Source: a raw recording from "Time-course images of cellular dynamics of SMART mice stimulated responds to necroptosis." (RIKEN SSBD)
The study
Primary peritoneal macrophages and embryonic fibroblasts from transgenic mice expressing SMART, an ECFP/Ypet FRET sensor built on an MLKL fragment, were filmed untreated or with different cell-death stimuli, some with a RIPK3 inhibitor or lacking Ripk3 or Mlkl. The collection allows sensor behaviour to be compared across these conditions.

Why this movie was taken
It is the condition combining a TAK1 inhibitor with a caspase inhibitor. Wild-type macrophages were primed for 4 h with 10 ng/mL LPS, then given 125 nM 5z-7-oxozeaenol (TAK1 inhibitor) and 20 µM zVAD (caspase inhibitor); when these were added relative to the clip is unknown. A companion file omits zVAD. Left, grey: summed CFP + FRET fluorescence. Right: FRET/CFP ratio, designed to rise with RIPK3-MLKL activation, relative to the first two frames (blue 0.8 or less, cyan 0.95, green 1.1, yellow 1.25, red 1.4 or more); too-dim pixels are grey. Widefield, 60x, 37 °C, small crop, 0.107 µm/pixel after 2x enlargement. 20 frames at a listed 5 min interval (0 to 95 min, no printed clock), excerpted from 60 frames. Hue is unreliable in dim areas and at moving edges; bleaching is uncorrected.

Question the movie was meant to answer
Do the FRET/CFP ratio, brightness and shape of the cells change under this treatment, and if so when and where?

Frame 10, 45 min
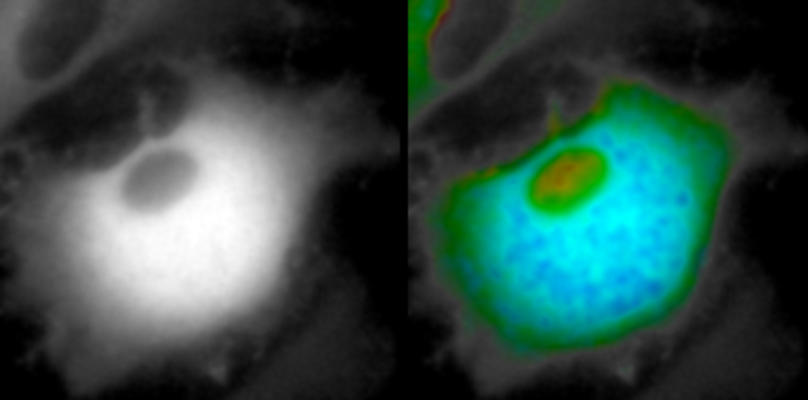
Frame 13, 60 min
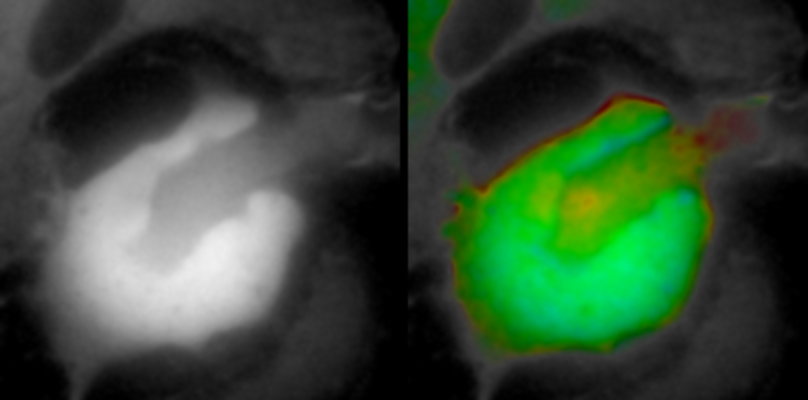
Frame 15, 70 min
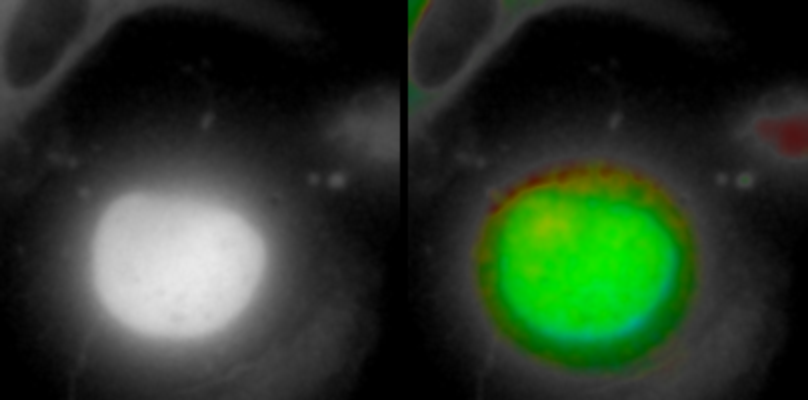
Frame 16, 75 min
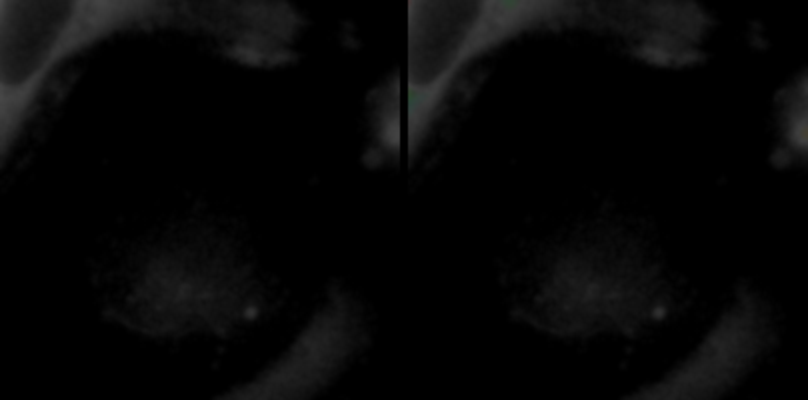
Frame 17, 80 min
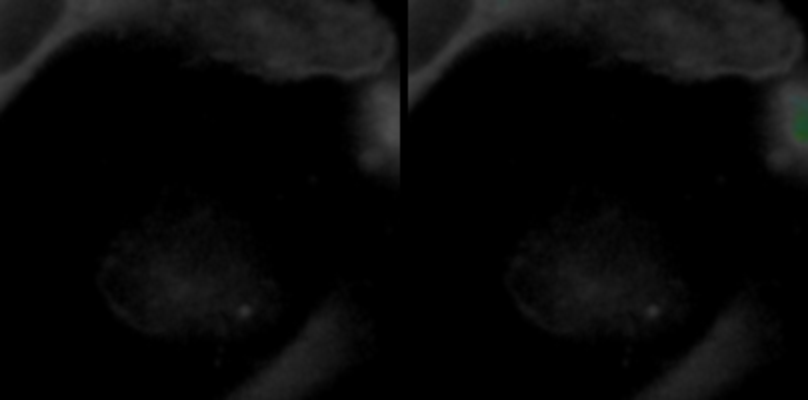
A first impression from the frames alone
A dim, sharp-edged body cuts deep into the macrophage just as its FRET/CFP ratio reverses from falling to rising. Seen: at 50 min a dim zone sits at the margin. By 55 min it reaches the nucleus, and by 60 min the bright cytoplasm is a C around it. By 65 min it has mostly closed and a dim body lies outside. Cytosolic ratio is lowest around 45-50 min and rises through 55-60 min. In widefield, a cell merely lying over the macrophage would add light, so a dimmer zone needs cytoplasm to be displaced or thinned there. Inference: a neighbour may have indented or partly invaded the macrophage (transient cell-in-cell or attack-like contact), or the macrophage may have made a large sensor-poor bleb or locally withdrawn its cytoplasm. The contact might trigger or hasten signalling, exploit a weakening cortex, or coincide by chance. Neither the background nor a simple drug-driven MLKL account predicts it.

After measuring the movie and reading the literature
A dim zone cuts into a dying macrophage
In one drug-treated mouse macrophage, a dim, sharp-edged zone opened from the margin to the nucleus about 15 to 20 minutes before the cell lost its sensor; it may be the dying cell rearranging itself or another cell pushing in, and nothing shows that it triggers the death signal.

First, what cannot be claimed. One cell (1 of 1) shows this event, no membrane dye or depth information exists, and the tests that would identify a second cell, or show that contact drives signalling, cannot be run on these files.

What is seen is real. A dim, sharply bounded area appears in the right lamella at 50 min, reaches the nucleus by 55 min, and leaves the bright cytoplasm as a C by 60 min. Zone intensity falls from 0.89 to 0.45 while far cytoplasm stays near 0.78, and the frame 12 loss is a single patch of 70.6 square micrometres. Closing by 65 min is only partial. The cell is round at 70 min and has lost its sensor at 75 min. The ratio is lowest at 45-50 min and rises to 1.10 by 70 min, so the timing also stands.

The cause is open. Rearrangement by the dying cell itself is slightly favoured (about 48%). Contraction was under way by 35-45 min. The companion cell, given no zVAD and with no intruder in sight, also develops stepped bright and dim borders in the 15 min before lysis, though around its whole core. A separate body wedging in is close behind (about 37%): the zone advances from one side, has a stepped edge, seems to blur the nucleus, and leaves a dim patch outside. Against it, no outline or second nucleus is visible, the nuclear-edge measurement did not change clearly, and the patch's later ratio does not match. The higher ratio of the dim material looked persuasive against one reference region, but other margins deviate as much in the second cell.

Could processing make it? Widefield projection cannot tell a lifted cytoplasm from one pushed aside, and the frame 12 light balance, with losses four times gains, does not fit plain sideways displacement. Background subtraction and smoothing could shift dim-area ratios, but not create a local cut lasting four frames. No timestamps confirm the spacing, and this is an excerpt, so a time gap is possible.

The trigger idea is not supported: contraction came first, ratio rose near and far in the same step, and the treatment itself is reported to raise the ratio.

The source paper, PMC9722793, reports that rise; the passages read do not mention the cut. The nearest opened relative of the intruder reading is PMC8167051, neutrophils crawling under endothelium. What is left as new is a one-cell description, worth checking in the uncropped recording.

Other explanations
1. A separate cell or membrane-bounded body wedges in, perhaps underneath, and is later squeezed out: about 0.37. For: advances inward from the margin, stepped edge with a smooth gradient inside, nucleus outline blurred by eye in frame 12, dim patch outside afterwards, and about 20% of plated peritoneal cells in the paper were not CD11b+F4/80+. Against: no outline or second nucleus; nuclear-edge gradient shows no clear drop (0.103 to 0.097); the ratio difference is within the spread seen in the other cell; the right-edge object has ratio >=1.4 in frame 15 but 1.06 to 0.92 in frames 17-19, so the same body is not followed.
2. Early local sensor change in the right lamella: about 0.08. For: higher ratio at frame 11, before most of the core rise. Against: dim regions and the nucleus read high without it, and it does not explain the loss of light.
3. Display, focus or excerpting artefact: about 0.07. A gap between frames cannot be ruled out without timestamps, but the zone spans four frames and far cytoplasm is steady; no repeated frames.
Contact as trigger: not supported. Contraction came first. From frame 11 to 12 the ratio rises 0.024 far south-west, 0.032 south, 0.032 near east and 0.062 at the west arm, so there is no gradient from the entry side. Deciding tests (membrane dye, 3D, faster sampling, onset against contact in many cells) cannot be run here.

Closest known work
PMC8167051 (passages opened): the nearest to the intruder reading. Neutrophils crawl beneath cultured endothelium on glass and deform round focal adhesions. Differs: labelled cells, endothelium, no necroptosis or sensor.
PMC9722793 (passages opened): the same experiment and ratio rise; no cut described in passages read.
PMC7305196 (passages opened): MLKL hotspots at epithelial junctions, and death of one cell hastens that of its neighbour. Differs: epithelium, no intrusion.
PMC6203740 (passages opened): SMART and release modes in cell lines; no intrusion found.
Abstract or search text only: PMC4800500 (T cells under endothelium mostly avoid nuclei), PMC9102690 (entosis), PMC5501695 (vesicles from necroptotic cells).
Left as new: only a single-cell description of a one-sided dim cut before lysis.

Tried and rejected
On rechecking, three claims in my first version were narrowed. The dim material's distinct ratio: the eight-sector control gives deviations of similar size elsewhere. The zone mostly refilling by 65 min: its centre is still 0.48. A separate body as leading explanation: a closer view of the companion cell shows sharp dim borders without an intruder, so the order was reversed.
Also tried: core solidity, rejected because the marginal nucleus dominates it; nuclear-edge gradient, no clear change; tracking the right-hand patch, merged with the cell until frame 15; ratio spreading from the zone, not seen; survival of the patch, not shown. First scripts failed on a missing module.

